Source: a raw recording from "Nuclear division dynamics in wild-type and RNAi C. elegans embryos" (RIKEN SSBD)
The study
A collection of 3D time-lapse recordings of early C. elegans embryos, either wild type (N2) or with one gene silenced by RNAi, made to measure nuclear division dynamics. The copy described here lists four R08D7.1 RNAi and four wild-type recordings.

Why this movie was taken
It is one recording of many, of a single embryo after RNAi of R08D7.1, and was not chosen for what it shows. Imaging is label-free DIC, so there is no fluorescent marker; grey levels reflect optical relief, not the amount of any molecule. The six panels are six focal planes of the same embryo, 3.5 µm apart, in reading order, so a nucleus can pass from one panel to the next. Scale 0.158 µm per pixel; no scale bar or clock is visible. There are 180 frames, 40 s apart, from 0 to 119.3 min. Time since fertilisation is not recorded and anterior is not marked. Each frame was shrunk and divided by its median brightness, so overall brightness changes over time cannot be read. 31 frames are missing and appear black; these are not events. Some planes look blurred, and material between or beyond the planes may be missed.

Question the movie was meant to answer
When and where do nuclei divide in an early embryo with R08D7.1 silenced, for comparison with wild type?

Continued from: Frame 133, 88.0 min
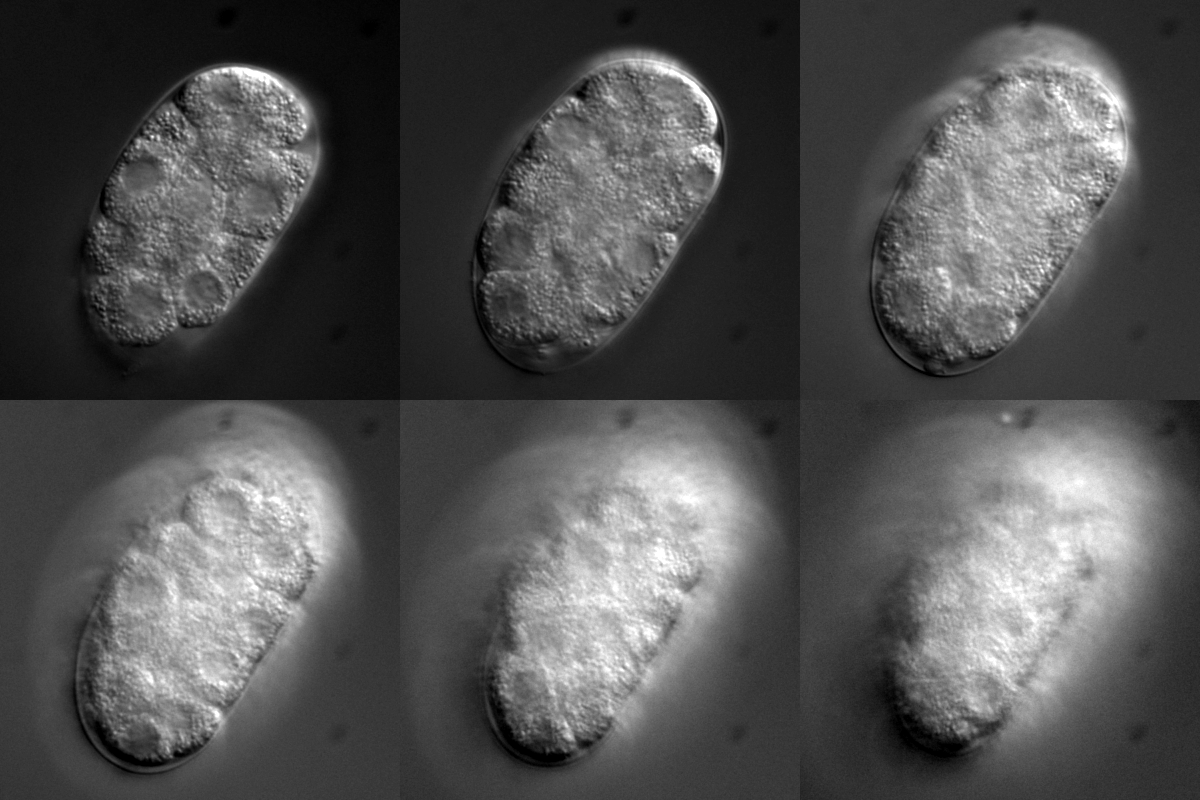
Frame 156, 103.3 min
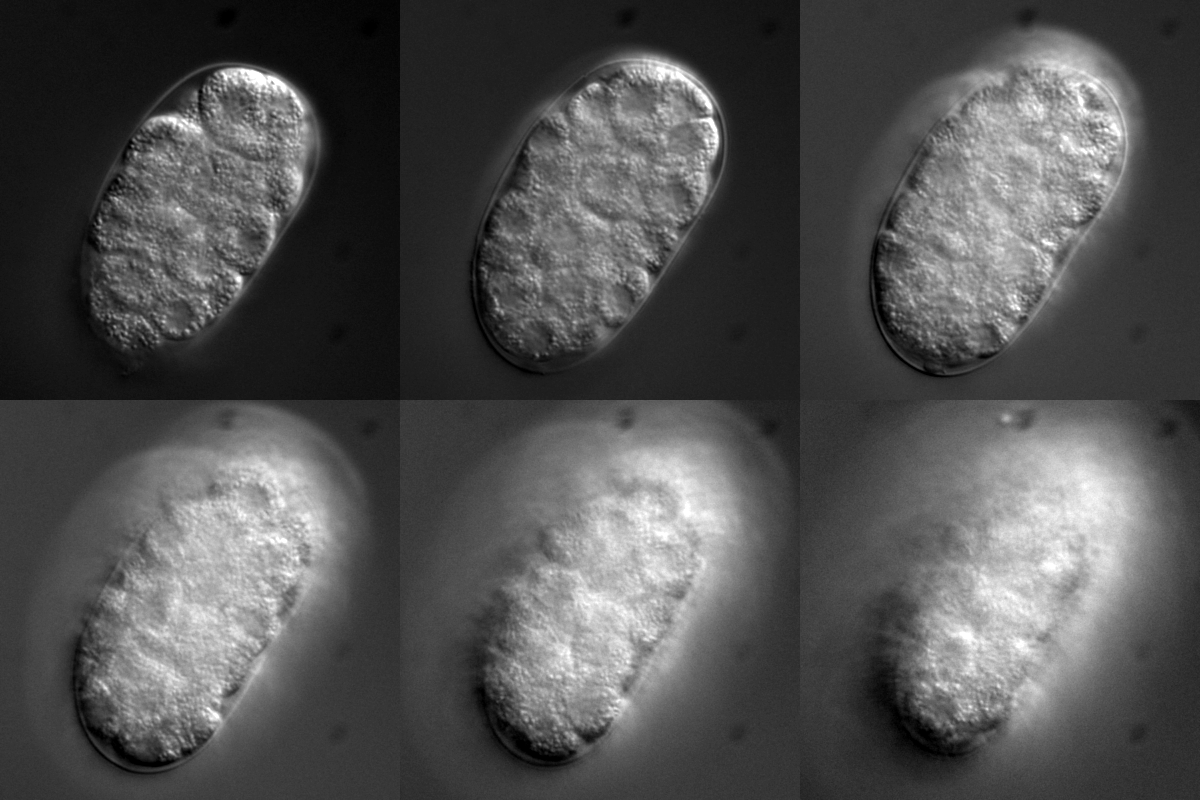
The AB descendants complete another nearly synchronous division and return to interphase, so the blurred nuclei at 88.0 min were probably entering mitosis. By 90.6 min several first- and second-plane nuclei have lost their outlines and rounded cell surfaces push into the embryo's middle, while an anterior flank cell keeps a sharp nucleus. About 17-18 min separates this entry from the last, slightly longer than before. In wild type, AB cycles also lengthen gradually and this round gives 32 AB cells; overlap prevents a count here.

By 98.0 min smaller cells with smaller re-formed nuclei line the flanks, and more discs are distinct by 103.3, as cleavage partitions a fixed volume. Missing frames hide most furrows.

A large posterior cell bulges apart from its neighbour across a cleft that opens at about 92 min and persists, and the opposite flank becomes slightly concave. Cortical tension or cells moving inward could cause either, but no ingression can be followed, so gastrulation remains unconfirmed. No division failure is evident.

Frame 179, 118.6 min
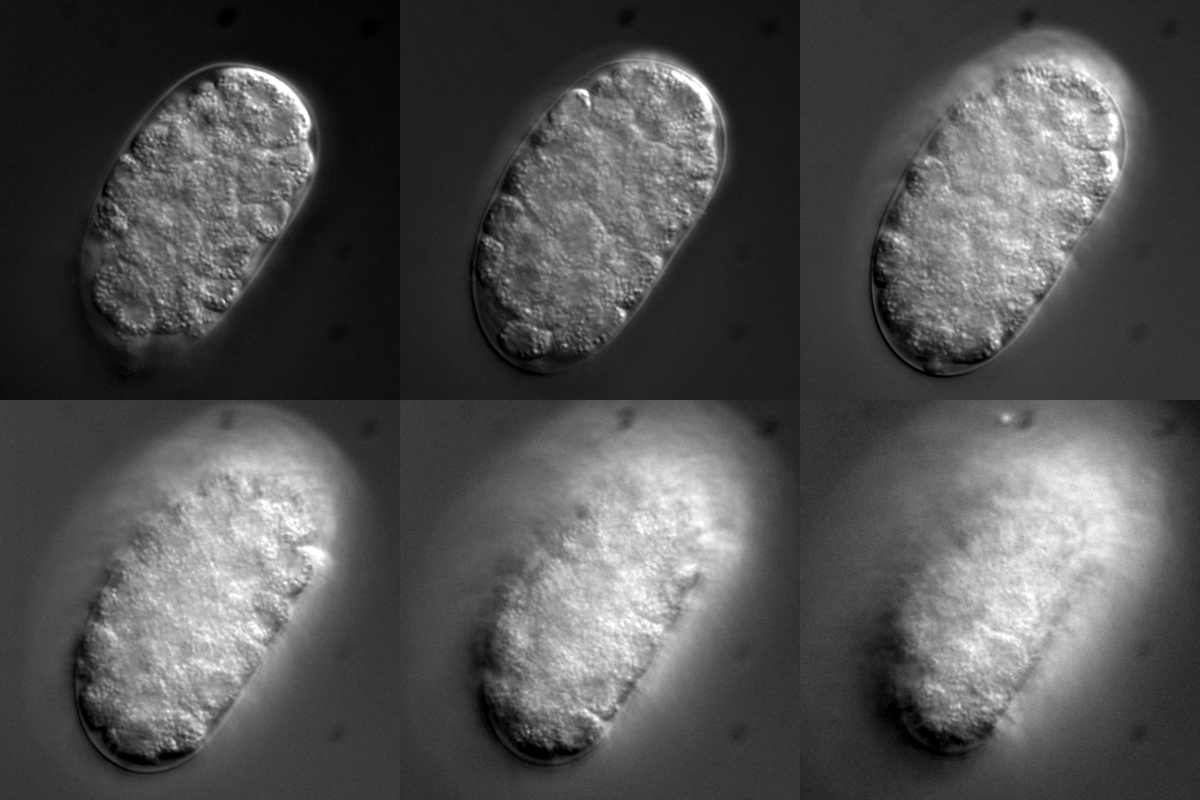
The embryo continues cleaving into smaller cells while its tissue closes up, and another round of division is probably under way. The large posterior cell still bulges beside its cleft, with a nuclear disc, at 106-108 min. The disc fades as the cleft shallows at 108.6, the cleft is gone by 110.0, and a smaller cell is marked off at that tip by about 113 min. The large cell therefore probably divided, though inward movement or displacement between planes could also remove it from view. A notch opens on the opposite flank by 108.0 min, and by 118.6 smaller cells scallop that end.

Timing varies between cells: near the anterior tip, discs are still distinct in the third plane at 116.0 min but lost by 118.6, suggesting mitotic entry, while other planes keep some smooth nuclei. In wild type, lineages drift further out of step as cycles lengthen. Here this is only suggestive, because nuclei are now small and overlapping.

The transient cleft fits division and shifting contacts, so it does not establish gastrulation. No arrest is evident, but a subtle delay would require tracked nuclei and the wild-type recordings.

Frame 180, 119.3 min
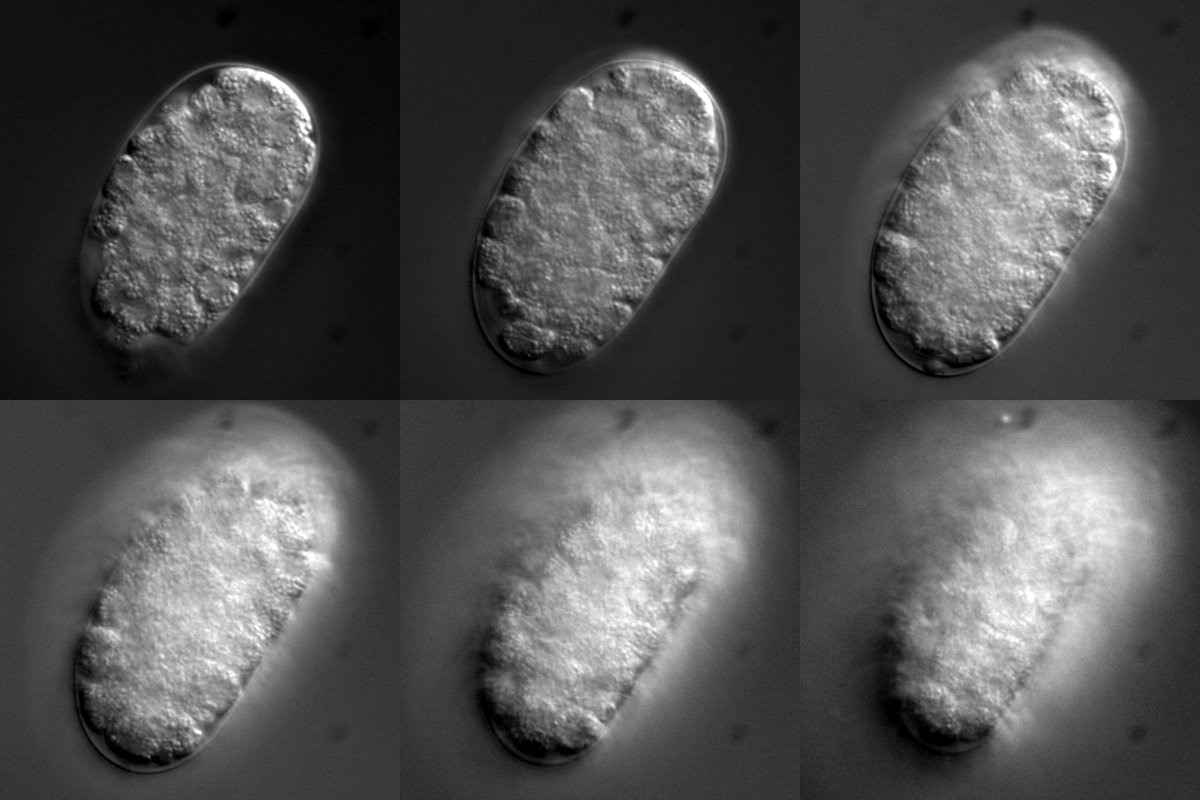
The embryo appears to be continuing the division round suspected at 118.6 min. Within 40 s, several smooth clearings change. A large one in the middle of the second plane becomes hard to trace, and one near the posterior flank in the third plane loses definition. At the anterior end of the first plane, a round clearing becomes longer and slanted, as if its nucleus is giving way to a spindle region. These changes fit mitotic entry, although a small shift between planes could mimic them.

The surface cells also round up. A notch separates two anterior cells in the first plane, and the flank scallops more deeply in the second and third planes, probably through raised cortical tension in mitosis. No new furrow can be followed to completion.

The recording therefore ends with the embryo apparently still cycling. It shows no gross division failure after R08D7.1 RNAi, but timing differences need the wild-type comparison.

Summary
The early *C. elegans* embryo divides a fixed volume of cytoplasm, and cell polarity and lineage-specific cell-cycle timing set where and when each cell cuts. The zygote relaxed its pseudocleavage furrow as its pronuclei met (6.7-7.3 min). The joined pronuclei then centred and turned, and a posteriorly shifted spindle divided the cell unequally into a larger AB and a smaller P1, with a furrow at 13.3 min and a boundary by 15.3. AB entered mitosis about 2 min before P1 (24.7-26 against 26.7-27.3 min), giving ABa, ABp, EMS and P2 by 32.7 min in the wild-type rhomboid arrangement.

The lineages then stepped apart: ABa and ABp entered mitosis at about 38.7-40 min, EMS cleaved at 44-45.3 and P2 at 47.3-48.7. Later AB mitotic entries clustered near 53-55, 70-72 and 88-90 min, and another probably began by 116-119. Between divisions, the cells pressed together and shifted within the shell. Nuclei re-formed and swelled each cycle but became smaller overall. Gastrulation could not be confirmed, and the embryo was still dividing at the end.

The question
This movie answers it partly. Division times and axes are fairly clear to about eight cells. The unequal zygote cut shows at 13.3-15.3 min and AB before P1 at 24.7-28.7. ABa and ABp divide at 38.7-40.7, probably left-right through the depth of the egg. EMS divides along the anterior-posterior axis at 42.7-45.3, and P2 unequally at 46.7-48.7, placing the probable P3 ventrally beside E. Later, waves are the most reliable: AB cells at 53.3-55.3, 70.0-72.6 and 88.0-90.6, with MS and E tentatively at 57.3-62.0, P3 probably at 70.6-72.6, and an unidentified ventral-posterior cell at 80.6-83.3.

I saw no gross division defect. Missing frames and overlap limit counts, knockdown is unverified, and a subtle effect needs tracked nuclei in all eight recordings.

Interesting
1. The deep pseudocleavage furrow vanished within about 1.3 min as the pronuclei met. At 0 min, cortical folds also lay between the smooth posterior cap and the waist, then cleared by 4.0 min, as if a smooth posterior domain were still expanding. Shared cell-cycle control could explain the relaxation, and cortical flow the clearing. The timing is secure, both causes uncertain. Myosin and PAR-2 reporters, with meeting delayed by dynein knockdown, would test both.

2. AB cycles lengthened from about 14 to 14-15, 16-17 and 17-18 min, then perhaps to 27-29. Gradual lengthening is normal in wild type; the last jump could be normal too, or a delay. Confidence is low for that jump. Histone-GFP lineage tracing at controlled temperature in both conditions would test it.

3. Deep clefts between cells opened at 60.6-62.0 min and at about 92, then closed by 67.3 and 110.0. Mitotic rounding may briefly outcompete adhesion. The opening and closing are clear, the cause a guess. Imaging HMR-1/cadherin and myosin, with membrane-marked wild-type controls, would separate weak adhesion from high tension.

